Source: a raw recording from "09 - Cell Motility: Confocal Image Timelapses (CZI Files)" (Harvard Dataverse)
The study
Live cells in hydrogels (3D culture inferred) were imaged hourly in three conditions: Control, Stiff (inferred: gel stiffening) and CondMed (inferred: conditioned medium), with three gels per condition, three fields per gel and four sessions. Species, cell type, gel composition, and treatment timing and dose are not stated.

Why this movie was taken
It is one routine recording of that collection, made for tracking cell motility; it was not chosen for what it shows. CondMed, gel 3, field 3. Left (grey): constitutive red reporter, maximum projection of 27 planes, nominally 5.67 µm apart, so movement in depth is not resolved. Right: the same signal in red over brightfield (middle plane only), used by the authors to track gel drift. 10x/0.30 confocal; field 639 µm, 1.07 µm/pixel; 10 frames, 1 h apart, labelled hours 15-24 (hour 0 undefined). Contrast is fixed within the movie; the brightest parts saturate. Drift in xy and focus is uncorrected: shared motion is gel or stage drift, and cells may brighten or fade by changing depth. Lack of red does not mean lack of reporter. Large round brightfield outlines are unidentified.

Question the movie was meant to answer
Do the cells move or change shape within the gel over these hours, and how much, once shared drift is taken into account?

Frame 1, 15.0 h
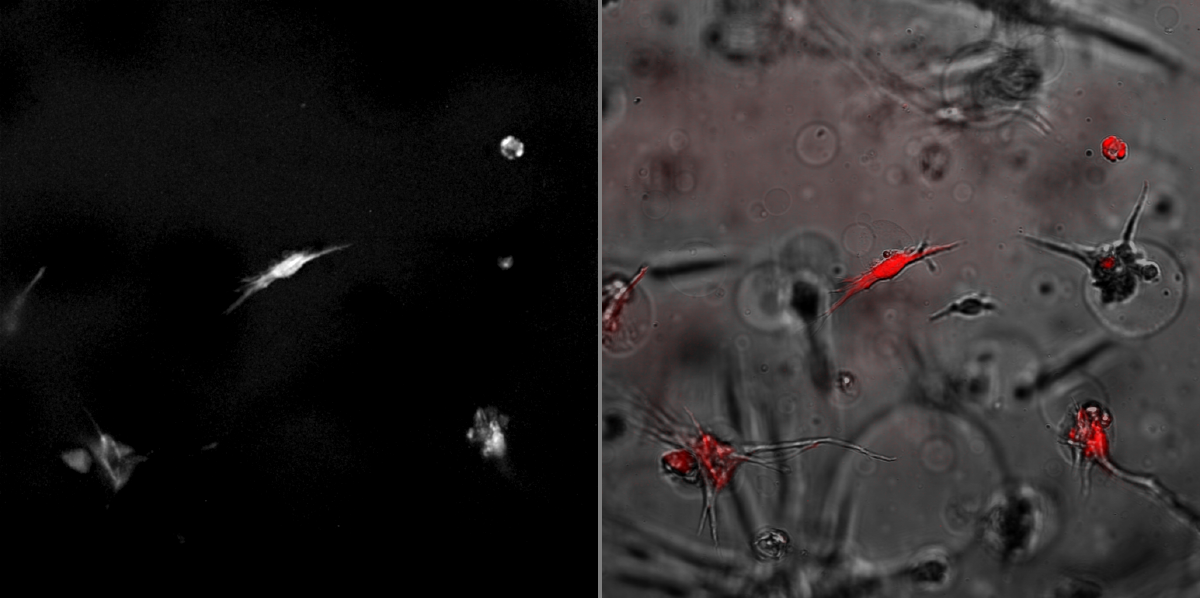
The cells are embedded in a hydrogel, where in other 3D cultures an elongated cell moves by pushing out actin-rich protrusions, gripping the matrix through integrins and pulling its body forward with myosin. It must also squeeze through the mesh or cut it with proteases, so gel stiffness and soluble factors, here presumably from conditioned medium, could both alter its speed. The next nine hours test whether these cells travel, or only remodel their arms around a fixed body.

At hour 15 the population is already mixed in shape, so much of the spreading happened before filming. The central reporter-bright cell is a polarised spindle about 150 µm long, with one tapered process at one end and several finer ones splayed at the other; a single frame cannot say which end leads. A compact, rounded cell about 25 µm across shows no protrusions; it could be unspread, dividing or dying. Two irregular reporter-positive groups, probably small clusters, have long arms, seen mostly in brightfield, that reach far into the gel. Several well-spread cells show little or no reporter signal, so tracking by reporter samples only part of the population. The large round outlines touching some cells might be voids or inclusions in the gel.

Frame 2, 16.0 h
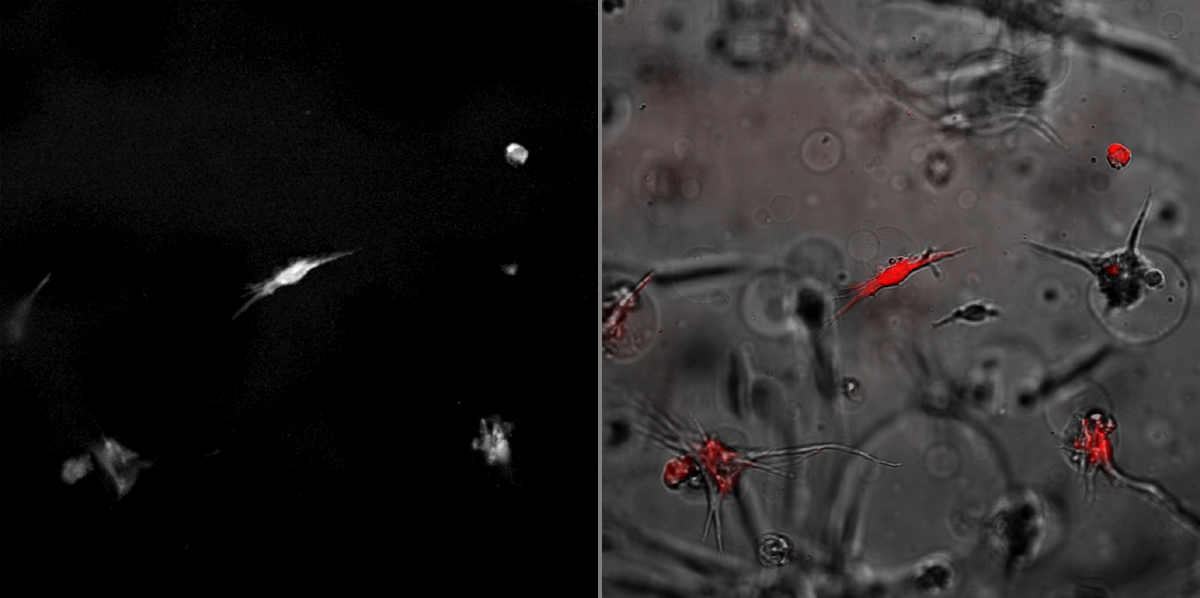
The reporter-bright cells hold their ground this hour, but a defocused cell above the two-part cluster appears to move. The central spindle, the rounded cell, the clusters and the round outlines all shift about 8-9 µm in nearly the same direction, so the gel or stage drifted. Once that is removed, the spindle's body shows no clear travel. Its tapered process may be about 6 µm longer in brightfield, too little to count as advance.

The defocused cell, a streak about 70 µm long without visible reporter, draws its near end away from the cluster, and its centre shifts roughly 30 µm. Body contraction after rear release would fit; gel drift does not, and structures around it keep their focus. Movement in depth can't be excluded. A second defocused body comes into view beside it.

The rounded cell goes from a beaded, ring-like reporter pattern to a more filled one without spreading; cortical blebbing, rotation or depth would fit, and it has not divided. The cluster's compact partner becomes lumpier and shifts several micrometres away from its spread neighbour, probably a partial retraction of contact.

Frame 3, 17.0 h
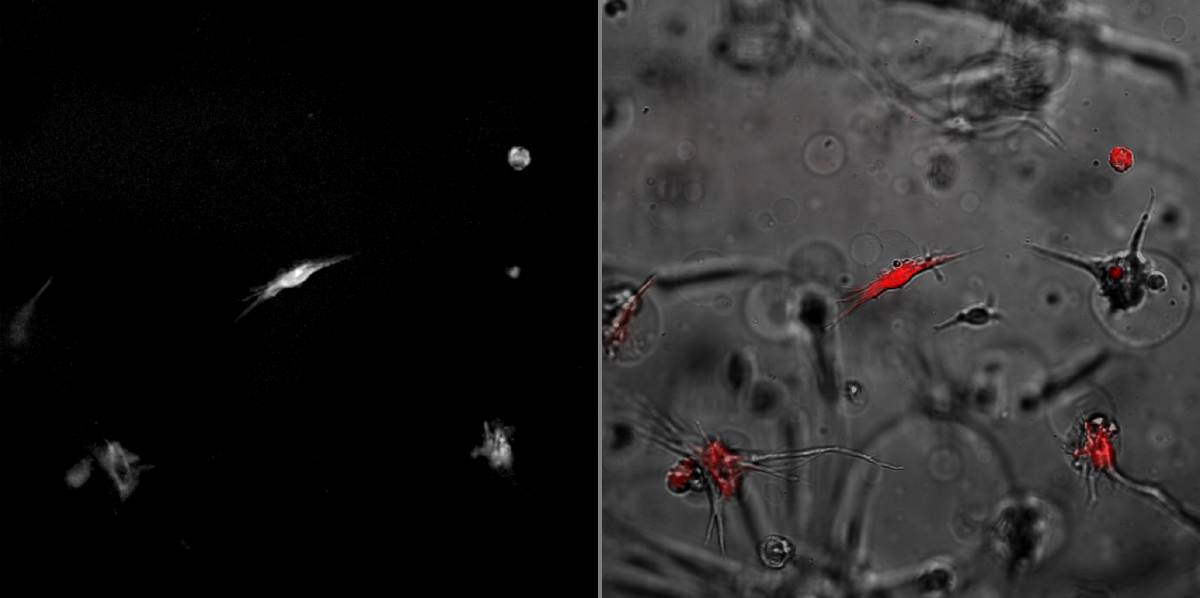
The reporter-bright cells stay put for a second hour, while the two defocused bodies above the cluster round up. The spindle, the rounded cell and the non-reporter cells all shift by about 4 µm the same way, as drifting gel would carry them. Beyond that drift, the defocused streak shortens from about 70 to 45 µm and its centre moves another 15 µm or so away from the cluster, mostly by drawing in its near end. Its neighbour condenses into a compact body about 30 µm across. Contraction after loss of grip would fit. Daughter cells would look alike too, but one was still elongated when the other appeared, so division isn't shown.

The spindle's tapered process reaches perhaps 6 µm further in brightfield, yet its reporter looks shorter. All reporter cells dim together this hour, so faint tips are easily lost and this isn't good evidence of retraction.

The two-part cluster's long arms hold position, probably through lasting adhesions. Its compact partner dims more than the other cells, so it may be changing depth or reshaping. The rounded cell looks patchy again and neither spreads nor divides.

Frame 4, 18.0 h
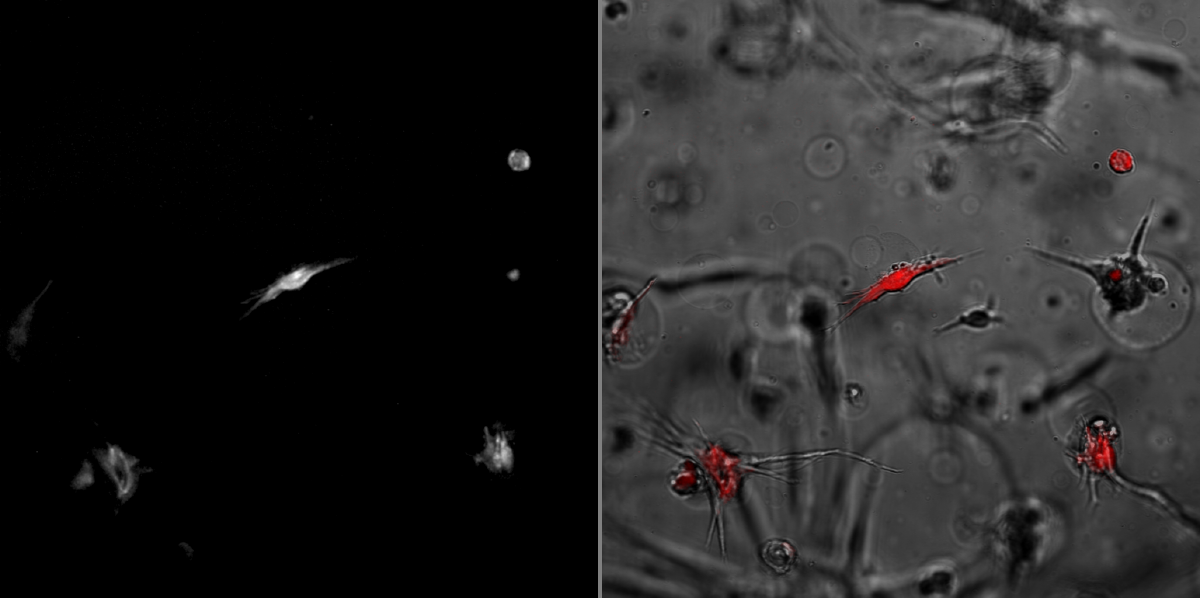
The reporter-bright cells still do not travel, and the defocused cell above the cluster comes close to the end of its own shift. The rounded cell and the other reporter-positive cells move about 3 µm the same way, so their displacement is again drift. The defocused cell stays compact, roughly 40 µm long, and its centre moves about 13 µm further from the cluster, as if a contracted body were settling. Its rounded neighbour holds its place.

The spindle's splayed processes look several micrometres shorter in reporter, and its tapered process gains no reach. Every reporter-positive cell is dimmer by a similar fraction, so thin tips may simply fall below detection; brightfield still shows the tapered tip in place. There is therefore no good sign of which end leads.

The largely non-reporter branched cell shows a clearer change: its upward arm looks nearly 10 µm shorter, while its sideways arm holds. Actomyosin retraction after adhesion loss would fit, as would the tip tilting out of the brightfield plane. The two-part cluster's compact partner regains a wedge-shaped outline toward its neighbour, so its earlier rounding wasn't lasting and gives little support for detachment.

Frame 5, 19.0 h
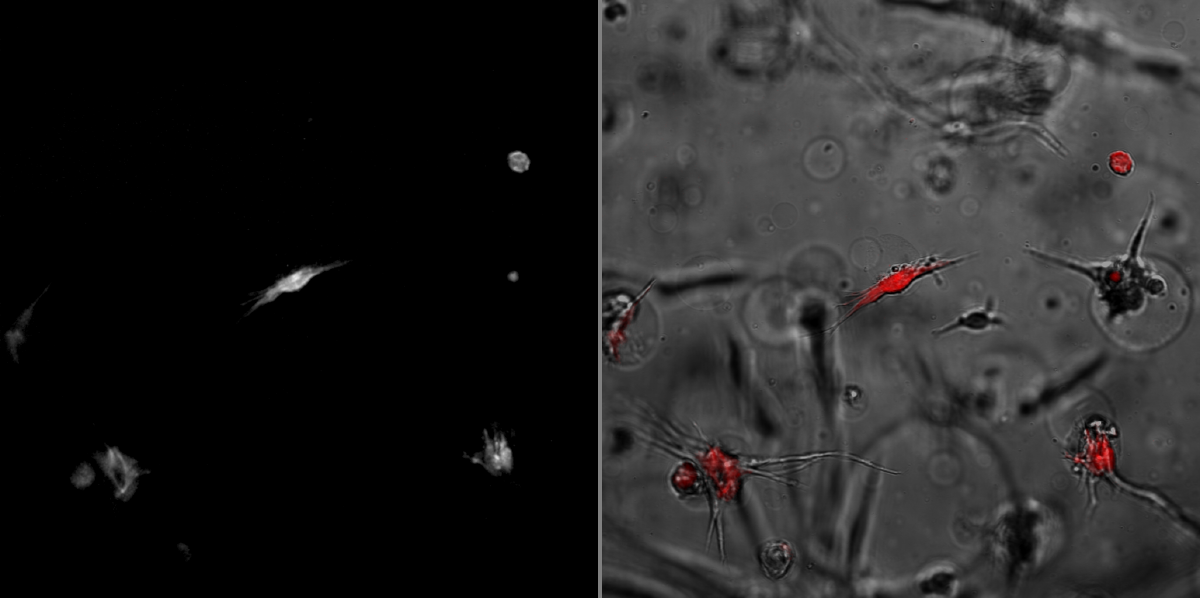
The reporter-bright cells keep their positions while both defocused cells above the cluster begin to elongate again. The nearer one goes from compact to a narrow streak, its dark centre moving about 17 µm toward the cluster; the farther one stretches to about 60 µm, its far end leading while its centre holds. Renewed protrusion would fit. Sharp cells and gel outlines keep their focus, so a shared focus shift is a weak explanation, but a tilt or change of depth in these cells remains possible.

The process-bearing group, the one with the long trailing arm, begins to show reporter in a short branched sideways arm. Brightfield already showed an arm there, and reporter signal elsewhere is no brighter, so cytoplasm may be entering it.

The branched cell's upward arm regains about 8 µm, so it either re-extended or had tilted out of focus; lasting retraction now looks unlikely. The spindle's reporter recedes slightly along its tapered process while brightfield shows the arm still there. The cluster's compact partner is rounder again without moving, which suggests fluctuation or rotation in place.

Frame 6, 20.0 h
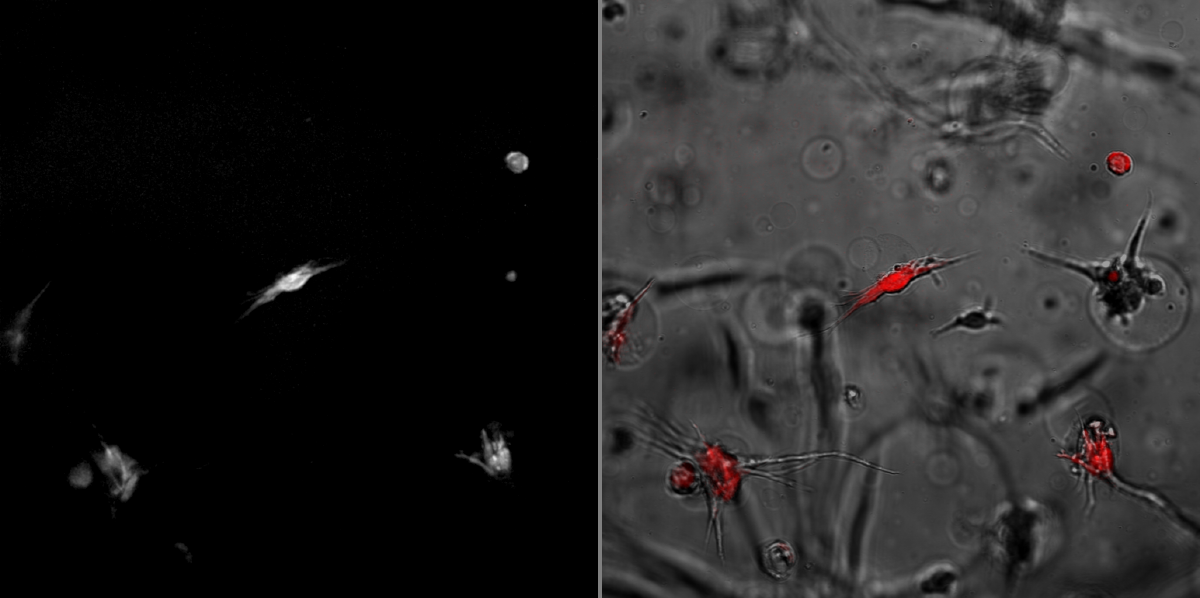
The process-bearing group fills its sideways arm with reporter while its body stays anchored. The branched signal reaches about 7 µm further than an hour ago, after allowing for the 2 µm shift shared by other cells, and brightens several-fold when those cells brighten only about a fifth. Brightfield shows an arm already there, its tip only a few micrometres further out, so cytoplasm moving into an existing arm fits at least as well as new actin-driven growth. A small change in its depth or angle could contribute.

The defocused cell nearest the cluster reverses: its streak shortens and its dark centre moves back about 10 µm, so stretching and recoil, or tilting, fits better than travel. Its partner keeps lengthening at the far end, to about 70 µm. The streak below the dark-centred cell beside the spindle also reaches about 25 µm further, perhaps as a growing arm.

The two-part cluster's spread partner brightens more than its neighbours and forms a dense band along one edge, perhaps a fold or thickened margin. Its long arms hold, and the rounded cell looks smoother without spreading.

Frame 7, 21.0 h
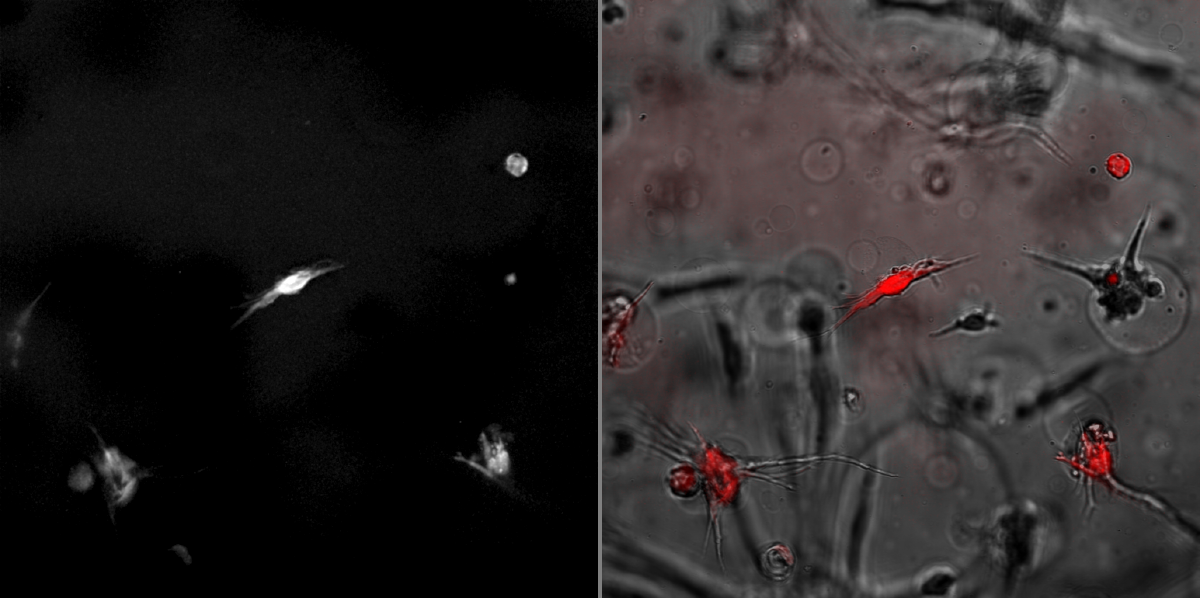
The reporter-bright cells stay in place, and the most active cell is again a defocused one. The cell farther from the cluster lengthens from about 73 to nearly 90 µm and thickens, mostly by extending away from the cluster, as protrusion would produce. Its compact neighbour disappears from view, leaving only a faint streak; it may have spread thin, left the brightfield plane or moved off. The streak below the dark-centred cell grows slightly longer.

The spindle moves about 4 µm with the rounded cell, as drift would carry it. Reporter reaches several micrometres further along its splayed processes, but all the reporter cells brighten together this hour and brightfield already showed fine extensions there. Thin arms becoming detectable explains this better than growth.

The process-bearing group's sideways process brightens beyond the shared rise, so that filling was not a one-frame flicker. Reporter also shows further into its trailing arm, with the detection caveat. A diffuse signal rises across cell-free gel, so the cells' brightening is poor evidence of higher expression. The branched cell's upward arm looks about 10 µm shorter again, consistent with its earlier fluctuation or tilt. The rounded cell turns patchy without spreading.

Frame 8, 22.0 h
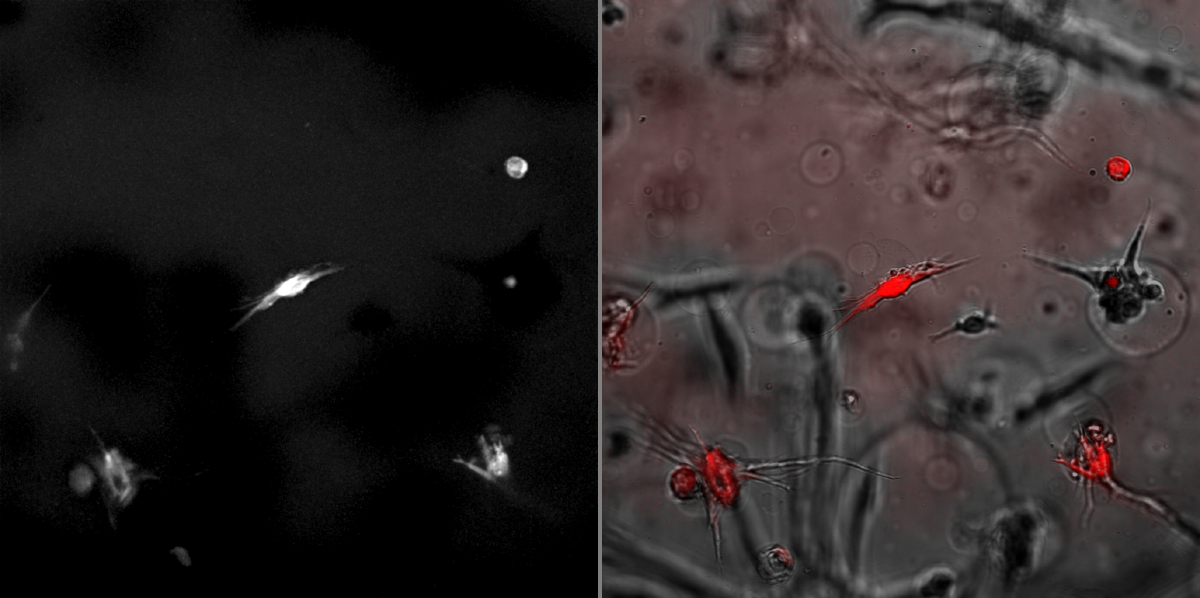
The reporter-bright cells remain anchored, while the defocused cell above the cluster continues to extend. It grows from about 90 to 105 µm, with its far end roughly 15 µm further from the cluster and its near end unmoved, as a protrusion from a held rear would look. The spindle and other reporter-positive cells shift about 2-4 µm together, as drift would carry them. The spindle's splayed processes keep their reach without going further. The process-bearing group holds its sideways process in place while its reporter brightens a little more, so it is probably stabilised by adhesion.

The branched cell's upward arm looks thinner and several micrometres longer, continuing its fluctuation. The rounded cell's rim is smoother, still without spreading.

The diffuse signal rises again, leaving the branched cell with its adjoining round outline, and a small cell lacking visible reporter, as dark silhouettes. Reporter cells and empty gel brighten together, so a shared change in illumination or detection probably contributes. The silhouettes add that cells exclude fluorescent material or block stray light; neither means expression has changed.

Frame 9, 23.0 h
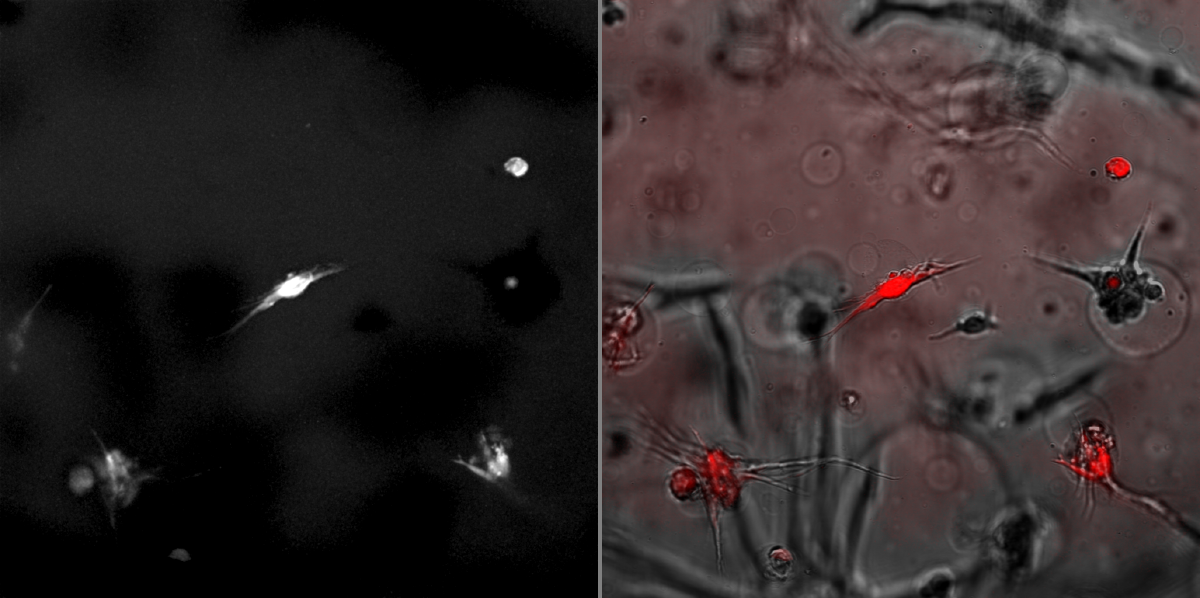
The reporter-positive cells remain anchored with almost no shared drift this hour, and the two-part cluster's spread partner rearranges its body between arms that stay fixed. Its reporter loses the ring around a dark centre and the dense edge band, becoming a broader, patchy mass with short irregular projections at one edge, while its long arms and round partner hold their places. Cytoplasm and cortex are probably reshaping around stable adhesions, though rotation or a depth change could also alter the pattern.

Above the cluster, the defocused elongated cell now extends its near end about 30 µm toward the cluster while its far end holds. Protrusion is the likelier reading, because sharp cells and gel outlines keep their focus. The streak below the dark-centred cell fades at the same time, so local tilt or depth change remains possible.

A small reporter-filled knob stands out on the spindle's flank, possibly a bleb, or one of the beads seen there earlier in brightfield now holding reporter. Reporter reaches slightly further along its tapered process, within its earlier fluctuation. The process-bearing group keeps its sideways process, and the rounded cell looks slightly flattened and patchier without spreading.

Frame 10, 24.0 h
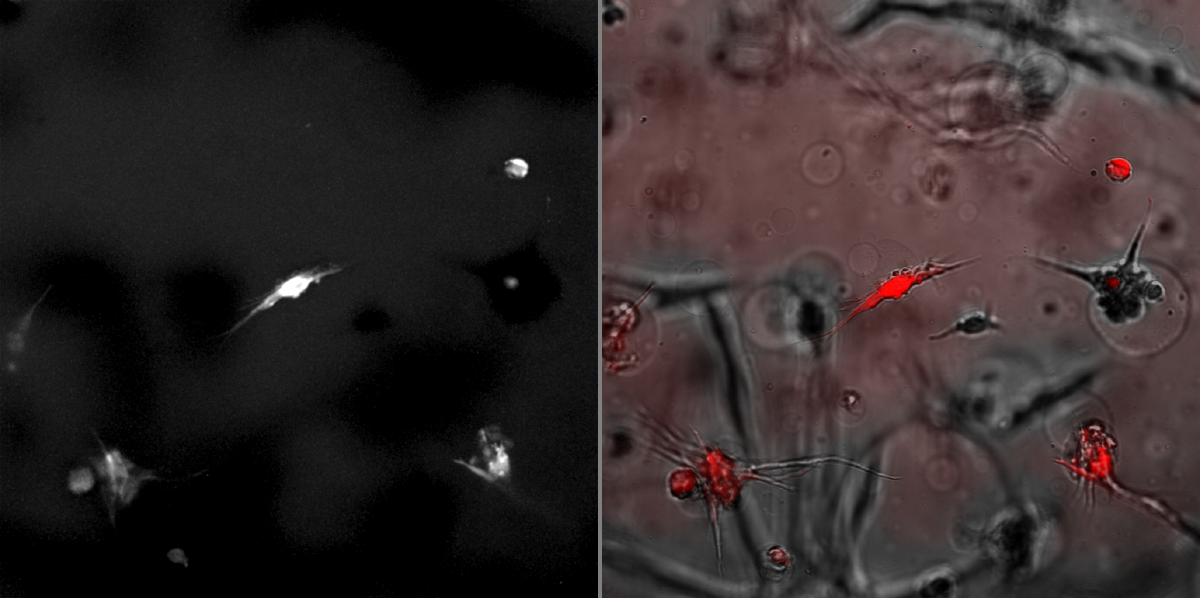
The reporter-positive cells end the recording where they began, remodelling around anchored bodies. Shared displacement this hour is only about 1 µm or less, and the spindle moves no further; another small knob appears on its opposite flank, possibly a bleb. Along its tapered process the bright reporter still ends about 10 µm short of its first reach, though the cell is now brighter overall and the arm persists in brightfield, so cytoplasm has probably withdrawn from it or it has tilted. The two-part cluster's spread partner keeps its broader, patchy form while its long arms stay fixed. The process-bearing group holds its sideways process, and the rounded cell still neither spreads nor divides.

The defocused elongated cell reaches about 20 µm further toward the cluster and is now about 160 µm long. A second step the same way favours protrusion, though depth is unmeasured.

Faint reporter is clearer near the tip of the branched cell's upward arm, possibly from weak expression.

Over nine hours, no reporter-positive cell clearly migrates within the plane; adhesion probably outlasts local protrusion and retraction. The defocused cell shows that larger movement can occur here. Without matched controls, none of this can be credited to conditioned medium.

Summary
Cells spread in a hydrogel can hold the matrix through lasting adhesions while actin and myosin extend, withdraw and reshape their arms. In 3D collagen, whether adhesions hold or retract depends on the balance between contractility and matrix rigidity [PMC4643399]. The reporter-bright cells here fit the holding case: from 15 to 24 h the spindle, rounded cell and clusters kept their places apart from shared drift.

One defocused cell without visible reporter behaved differently. From 15 to 18 h its centre moved roughly 50-60 µm away from the two-part cluster as it contracted from about 70 to 40 µm; from 19 h it elongated again, to about 160 µm by 24 h. A neighbouring body rounded up, stretched, recoiled and left view by 21 h.

Among reporter cells, changes were local. The process-bearing group's sideways arm, present in brightfield from 15 h, filled with reporter from 19 to 22 h and stayed filled. The cluster's spread partner rearranged its body by 23 h between fixed arms. The rounded cell neither spread nor divided.

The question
The movie answers partly. From 15 to 24 h gel features and reporter-positive cells shift together by about 21-23 µm, leaving residual in-plane travel of no more than about 4 µm, within the uncertainty. Reporter-positive cells therefore show no clear migration. They change shape modestly: the sideways arm's reporter spreads over 10-15 µm between 18 and 20 h, mostly along an existing arm, and the spindle's tapered arm lengthens by perhaps 12 µm in brightfield by 17 h. The 15, 18, 21 and 24 h frames show much larger movement and reshaping in the defocused cell, which tracking by reporter would miss.

Reporter brightness falls until about 19 h and recovers by 24 h in all these cells, and similarly in a control field, so changes in faint tips, such as the spindle's splayed ends, mostly reflect detection. Movement in depth and any effect of conditioned medium remain unresolved.

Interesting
The defocused cell contracts, shifts, then extends both away from and back toward the cluster. That sequence resembles a migration cycle of elongation, body translocation and rear release, described for fibroblasts in degradable gels [PMC3857815], but here it may include movement in depth. Confidence is moderate that the cell moved, because its surroundings keep their focus, and low for guidance by the cluster. Stacks with a membrane dye and matrix imaging, with shorter intervals, would test it.

A small round cell beyond the two-part cluster shows little reporter at 15 h, a faint signal by 18-20 h and a clear one from 21 h. It brightens more than other cells, so its reporter may be rising or its depth changing; confidence is moderate that the change is its own. Background-corrected intensity through the full stack would separate these.

The branched cell holds a compact reporter spot throughout, while most of its body lacks visible signal. It could be an engulfed fragment, a small reporter cell within a group, or uneven reporter. The spot's persistence is certain, its identity unknown; membrane and nuclear stains with high-resolution stacks would tell.

